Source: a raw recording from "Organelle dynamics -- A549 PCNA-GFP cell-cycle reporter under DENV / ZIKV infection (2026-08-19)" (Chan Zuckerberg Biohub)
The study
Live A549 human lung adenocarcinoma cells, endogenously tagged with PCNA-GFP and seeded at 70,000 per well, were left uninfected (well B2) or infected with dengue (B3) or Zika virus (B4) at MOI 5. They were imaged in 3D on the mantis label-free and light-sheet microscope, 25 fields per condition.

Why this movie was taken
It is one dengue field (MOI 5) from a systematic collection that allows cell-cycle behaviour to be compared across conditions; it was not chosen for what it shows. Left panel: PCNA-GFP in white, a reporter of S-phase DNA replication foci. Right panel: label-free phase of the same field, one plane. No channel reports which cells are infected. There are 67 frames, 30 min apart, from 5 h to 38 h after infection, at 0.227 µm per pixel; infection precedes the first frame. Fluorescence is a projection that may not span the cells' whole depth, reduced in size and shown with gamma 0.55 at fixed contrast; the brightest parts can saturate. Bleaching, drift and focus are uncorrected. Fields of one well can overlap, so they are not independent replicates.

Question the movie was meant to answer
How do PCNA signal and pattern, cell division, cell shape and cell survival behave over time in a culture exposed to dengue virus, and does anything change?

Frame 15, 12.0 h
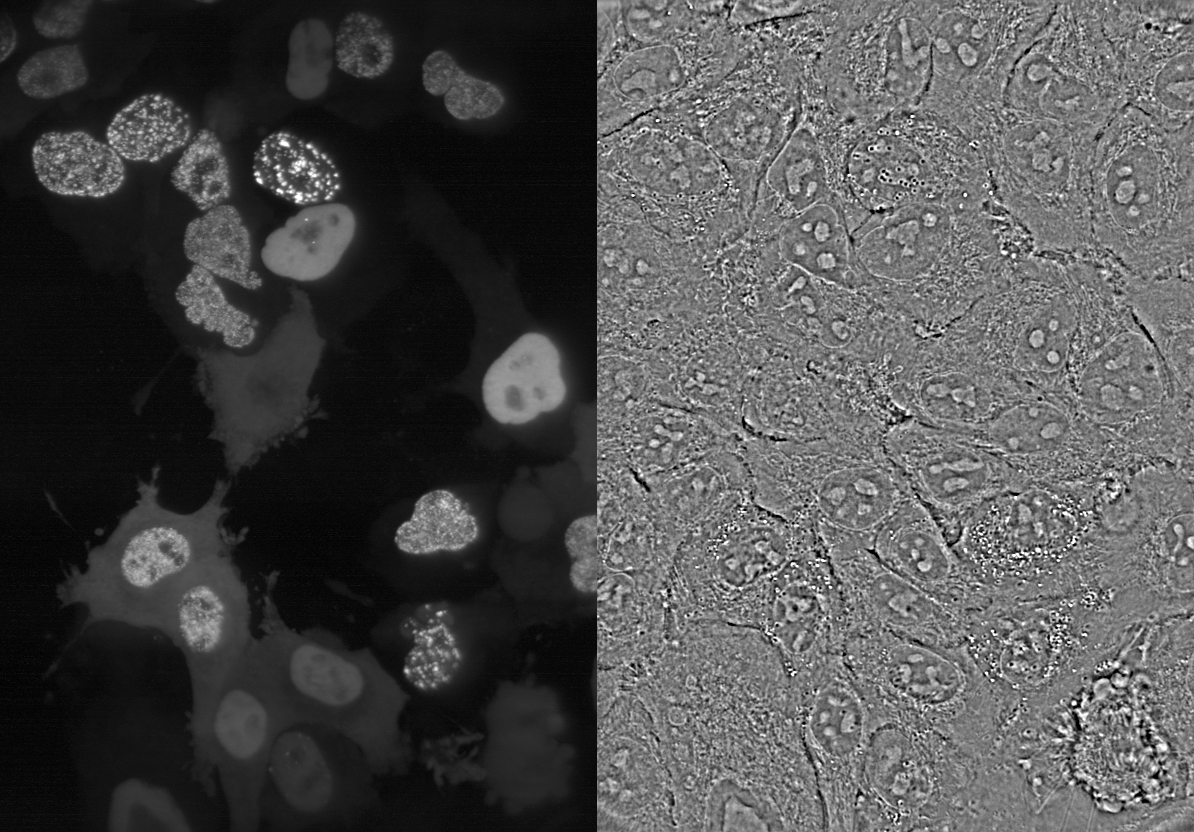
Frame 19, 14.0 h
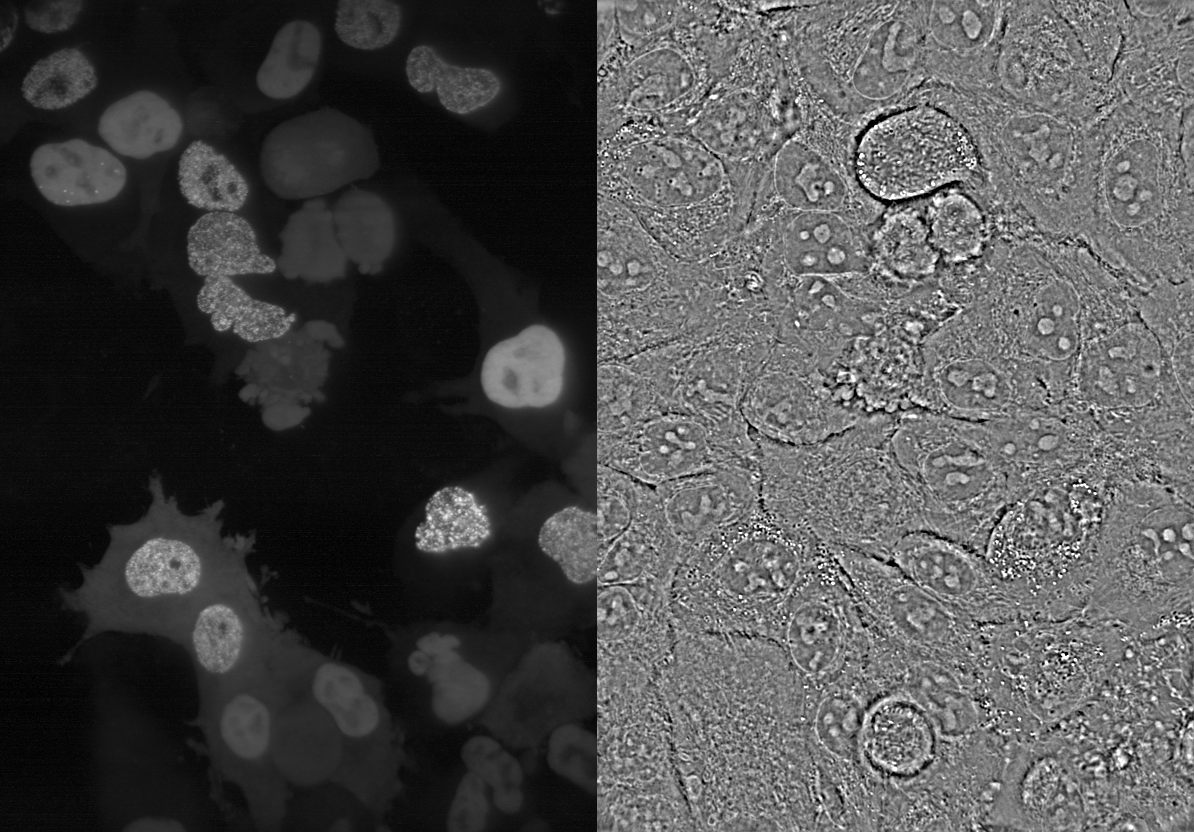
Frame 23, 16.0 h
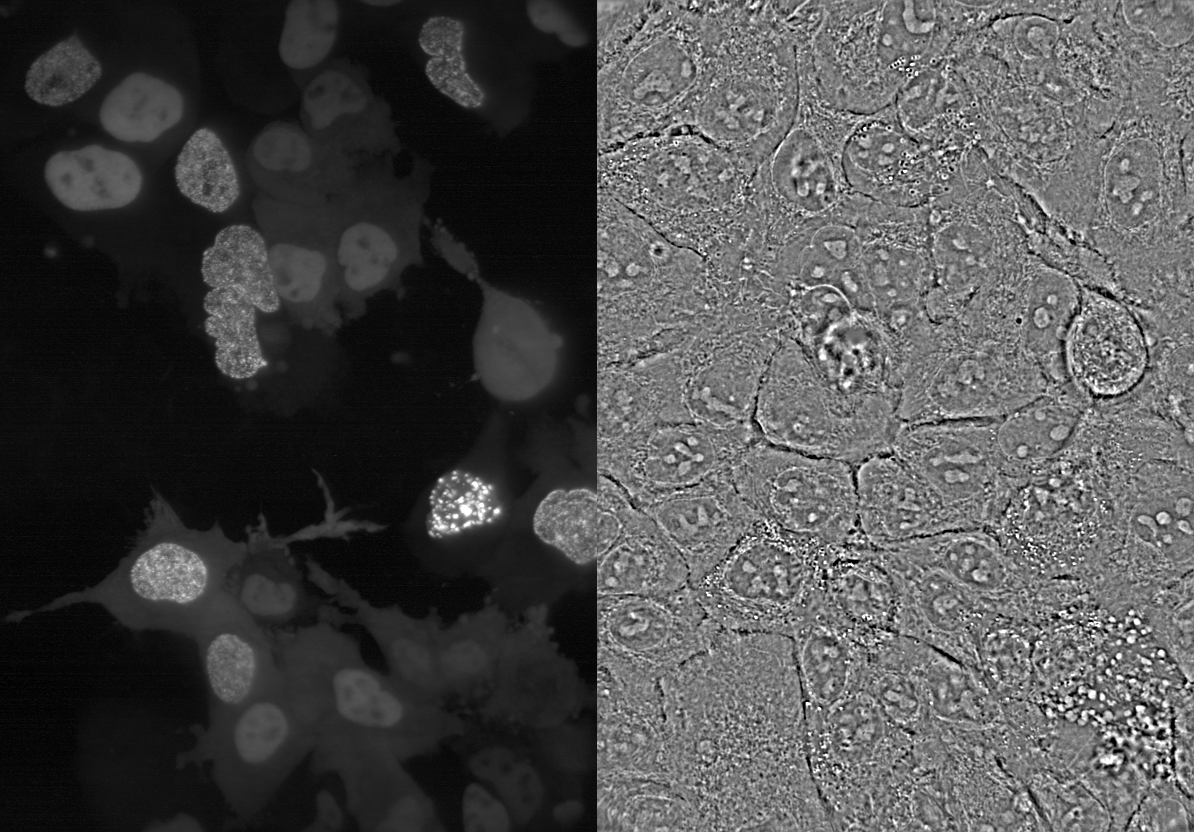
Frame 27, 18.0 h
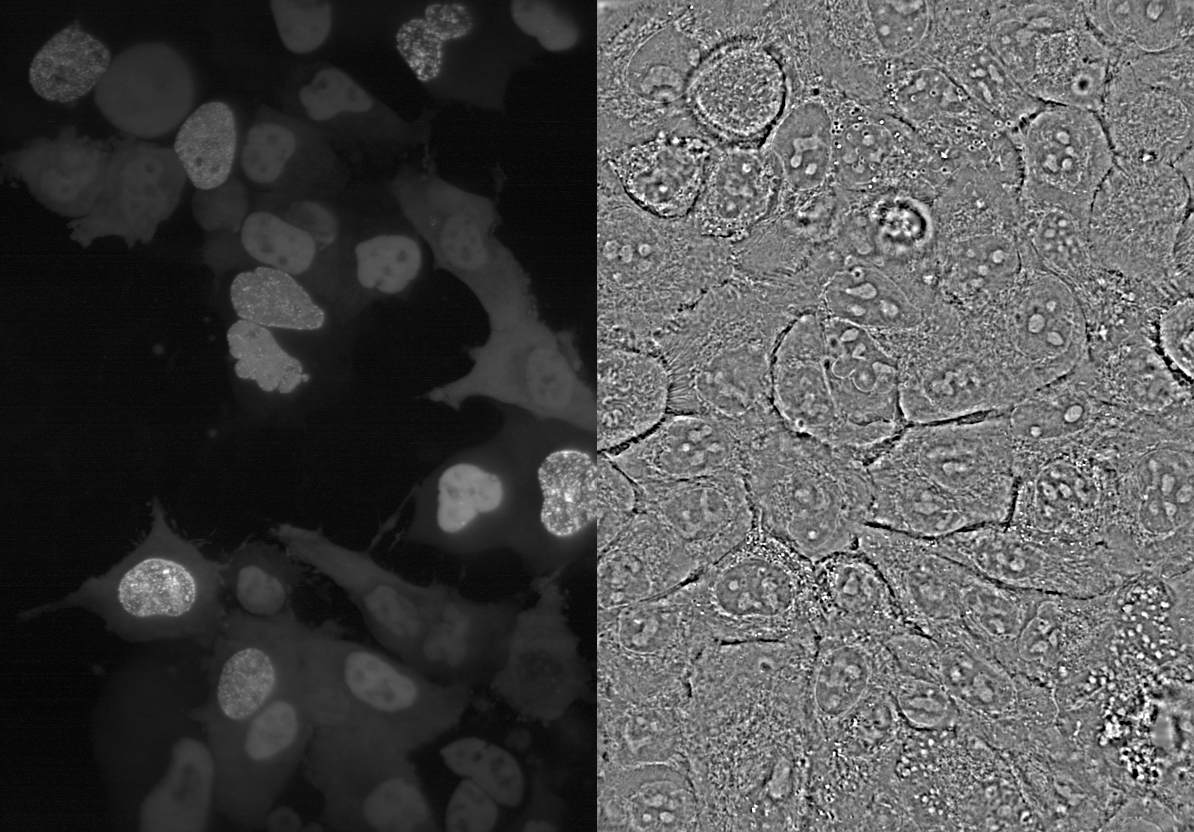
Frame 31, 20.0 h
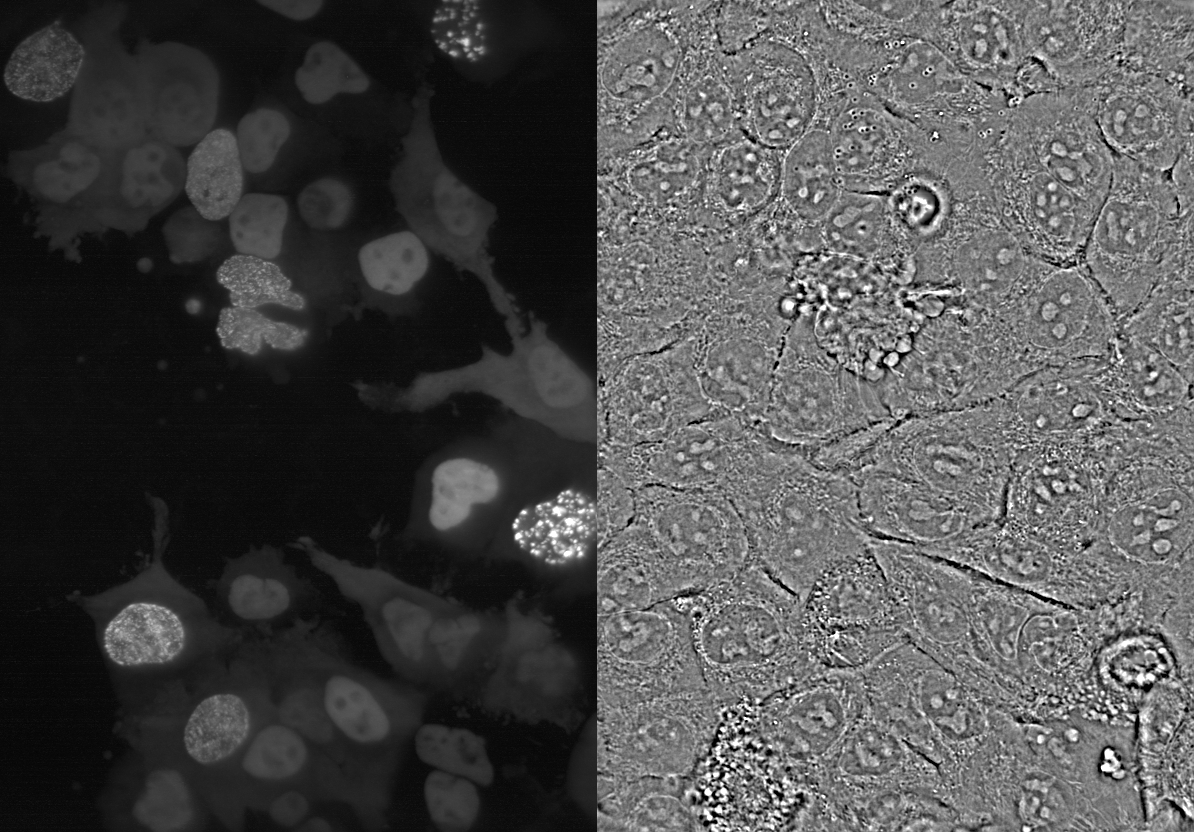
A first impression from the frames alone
A further nucleus seems to finish replication near 19-21 h, then stays smooth for about 17 h without mitosis or death. Seen: this nucleus gains foci by about 11.5 h, keeps fine foci to about 18 h, is nearly smooth by about 19-21 h, and appears as a smooth oval in every later frame shown to 38 h. The notes record its S-phase entry but not what follows. Inference: if it is one nucleus throughout, the gap is much longer than the 1-4 h G2 of early cells and longer than that of the lower-left pair, fitting G2 arrest or exit into a tetraploid G1-like state. PCNA cannot separate these, and an undetected division is the main alternative.

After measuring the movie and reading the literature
DNA copying seems to stop midway under dengue
In a dengue-exposed culture, one nucleus began copying its DNA, lost its copying spots after about six hours without the usual end-of-copying pattern, and stayed intact and undivided for 21 more hours; 10 of 15 clearly scored dengue-exposed nuclei lost their spots this way, against 1 of 10 uninfected nuclei.

First, what could not be tested: no channel shows infection, DNA content or DNA synthesis, so neither a viral cause nor incomplete replication is shown. And for nuclei entering S before 16 h, the group that includes the target, dengue did not differ significantly from control (3 of 8 against 0 of 3, p 0.49).

Seen: the nucleus is followed in all 67 frames without division, swap or death. It entered S at 11-11.5 h. Its foci collapsed in one interval, 17.0 to 17.5 h (granularity 0.18 to 0.11). Weak texture lasted to about 24 h, then it was as smooth as in G1. The reader's 19-21 h is late; the gap is 21 h, or about 14 h if the texture counts. Four other focal nuclei kept their foci across the drop and sharpness was steady, so focus or display did not cause it. The projection may miss some depth and the gamma compresses contrast, so very faint foci could be hidden; but the same display shows late foci clearly in neighbours.

The reader took smoothness as completed replication. In uninfected nuclei S ends with few, large, bright foci after about 13-16 h. The target lost its foci after 6 h and never showed them. Stalling or early ending of S is therefore likelier than G2 arrest or a tetraploid G1-like state, by inference (about 60%).

My earlier tally mixed criteria, so I rescored 52 nuclei under one entry rule, shuffled and unlabelled, though I had seen some before. Clear fades without late S: dengue 10 of 15, uninfected 1 of 10, Zika 0 of 9. For entry at 16-26 h: 6 of 6, 1 of 7 and 0 of 7. Against the claim: five dengue nuclei finished normally, two held foci for more than 15 h without the late stage, one lost and regained them, and one uninfected nucleus faded. Nuclei within one well are not independent, so p values (0.012 overall) are only descriptive. Culture stress remains a strong alternative; the crowded Zika field argues against crowding alone, but it is a single field.

No paper accompanies the record. The nearest work opened shows that shutting down translation slows replication forks in drug-treated U2OS cells; dengue represses translation, also in A549, without raised eIF2α phosphorylation in Huh7. Published mitotic bypass does not involve virus. What is left as new is the loss of foci before late S in live dengue-exposed cells; my search was limited to open papers. The decisive test is EdU, DNA content and viral stain on tracked nuclei.

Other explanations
Completed S then G2 arrest (about 15%). For: area grew about 30%, no mitosis for 21 h. Against: no late pattern, under half the control S duration.
Completed S then exit to a tetraploid G1-like state (about 10%). For: smooth, slowly falling PCNA. Against: same.
Replication continuing with foci too faint to resolve (about 10-15%). For: weak texture to about 24 h, falling signal. Against: one-frame drop while neighbours kept foci; no late foci in 21 h.
Undetected division or identity swap (<2%): tracking is continuous at 30-min steps.
Focus, bleaching or projection artefact (<3%): see a check.
As cause of the group difference, general culture stress instead of a direct viral effect (about 40%). For: one well per condition, dying neighbours, sparser uninfected fields, one fading uninfected nucleus. Against: the crowded Zika field, also infected, gave 0 of 9; but that is one field.

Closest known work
Nearest: PMC7366693 (opened). Integrated stress response slows replication forks within 1 h through histone shortage and R-loops in U2OS; discusses virus infection. Same: stress hinders replication. Differs: drugs, EdU and fibres; no flavivirus, no live PCNA. Left as new: loss of PCNA foci before the late-S stage in single live dengue-exposed cells, with the count.
PMC5225315 (opened at passages): dengue represses host translation, including in A549, with eIF2α phosphorylation basal in Huh7. The passages read do not address DNA replication.
PMC12316910 (opened at passages): G2 damage gives mitotic bypass to tetraploid G1 arrest. Closest to the reader's idea; starts from G2, no virus.
PMC10338338 (opened at passages): S/G2 cells exit to a 4N G0-like state after loss of CDK4/6 activity or mitogens.
PMC9093132 (opened at passages): Zika in neural progenitors gives DNA damage and unscheduled mitosis, a different outcome.
PMC3447815 (not opened): live PCNA staging of early, mid and late S. PMC5464964 (not opened): endogenous PCNA as cell-cycle reporter.

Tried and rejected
My first tally (11 of 15 dengue, 1 of 10 uninfected, p 0.004) is withdrawn: cases were chosen with two different criteria, only the non-late cases were checked by eye, and the totals were typed in. A check's looser criterion also listed late-pattern dengue nuclei that it left out. Checks replace it with one entry rule for all six movies and every nucleus scored.
Automatic S-exit counts contained errors: bright neighbours leaking into a mask, an S phase called ended while still focal, a death scored as an exit. Not used as the result.
Restricting to 12 h or more of follow-up weakens the difference but keeps it: dengue 8 of 13 against 1 of 9 or 1 of 10 by my printed counts (8 fades and 5 late; 1 fade and 9 late; p 0.029), so 1 of 10.
Long smooth periods alone are not abnormal: some uninfected nuclei stay smooth for over 20 h. Bleaching could not be calibrated. Synchronised loss in the nearby lobed pair at 17.5-18.5 h was tested as a focus event and rejected. That pair (S about 12 h, no late foci, death near 20.5 h) is not in the tally.

